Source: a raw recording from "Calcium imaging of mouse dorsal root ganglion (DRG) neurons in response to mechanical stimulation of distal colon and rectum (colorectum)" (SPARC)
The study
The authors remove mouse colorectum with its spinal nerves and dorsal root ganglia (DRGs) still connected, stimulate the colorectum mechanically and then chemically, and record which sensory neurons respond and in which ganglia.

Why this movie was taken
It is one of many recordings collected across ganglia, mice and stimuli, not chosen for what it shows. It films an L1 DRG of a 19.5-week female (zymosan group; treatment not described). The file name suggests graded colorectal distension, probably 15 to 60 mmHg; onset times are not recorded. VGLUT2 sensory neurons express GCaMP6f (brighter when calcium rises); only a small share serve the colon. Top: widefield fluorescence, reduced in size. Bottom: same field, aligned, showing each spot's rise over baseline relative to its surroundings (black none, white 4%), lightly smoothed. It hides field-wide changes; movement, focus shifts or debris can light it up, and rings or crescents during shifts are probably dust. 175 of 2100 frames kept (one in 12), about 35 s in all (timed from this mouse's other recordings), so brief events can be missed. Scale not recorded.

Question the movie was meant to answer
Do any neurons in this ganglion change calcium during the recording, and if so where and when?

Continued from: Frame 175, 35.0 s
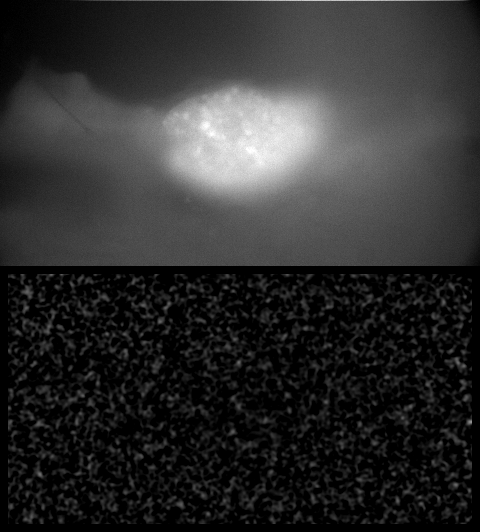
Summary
The L1 ganglion holds sensory cell bodies whose peripheral axons carry spikes from the body, a few of them from the colorectum. Spikes that invade the soma open voltage-gated calcium channels and brighten GCaMP6f, and pumps and buffers then lower calcium again. Here most neurons showed no detectable rise.

A lower-half soma gave about a dozen separate calcium transients of roughly 2 to 5%, peaking near 0.4, 1.0, 2.2, 2.8, 3.6, 4.8, 5.8, 7.2, 8.3, 10.3, 12.5 and 21.9 s, so its discharges became rarer. A compact spot near the upper margin was raised at 0 to 0.8 s. A wider upper-half spot rose from 19.1 s, peaked at 19.7 to 20.3 s, held a plateau and faded after about 23.5 s; fainter signals at its site came at about 8 to 9 and 25.5 to 25.9 s. Another small spot near the upper margin appeared at 34.4 s and was still present at the end.

The preparation made brief tugs and two abrupt, held displacements, from 18.7 to 23.4 s and, about twice as large, from 25.3 to 30.1 s. A patch among the lower bright somata mostly followed movement.

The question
Yes, for at least one neuron. The lower-half cell changed its calcium repeatedly, with fast rises and half-second to one-second falls while the ganglion was nearly still. The upper-margin cell at the start is a probable second. The wider upper-half spot is a possible third, unresolved because its main rise began and ended with the held displacement; the late upper-margin spot is too brief to judge.

The held displacements lasted just under 5 s, grew in size and began 6.6 s apart. They fit the last two of four 5 s pressure steps, as used in a related preparation (PMC6513768), and a second distension recording of this ganglion shows the same pattern. This is an inference from movement. The lower-half cell does not follow these steps: it fired most before them. Brief, deep or field-wide responses could have been missed.

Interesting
The lower-half neuron looks spontaneously active rather than driven by distension. It was firing at the first frame, and the same soma was intermittently active in another distension recording and, to different degrees, in two mucosal-shear recordings of this ganglion. Ongoing activity is fairly likely; whether zymosan, dissection injury or a stimulus outside the record drives it is unknown. Pressure-synchronised recordings, long baselines and cutting the nerve from the gut, compared across treated and control mice, would separate these.

The wider upper-half spot could be a stretch-responsive afferent. It rose with the same held displacement in both distension recordings, but it also rose in the shear recordings and hardly at all during the larger final pull. A stretch-responsive neuron should usually answer the stronger step too, so confidence is low. Recording at several focal depths, with a calcium-insensitive reference fluorophore, would test it.

The strongest pull gave no clear, lasting soma signal, so tension on these tissues did not readily excite visible neurons. Confidence is low, since pressure is unknown and refocusing masks weak signals. Tracing colon-projecting somata before imaging would show whether any lay in focus.

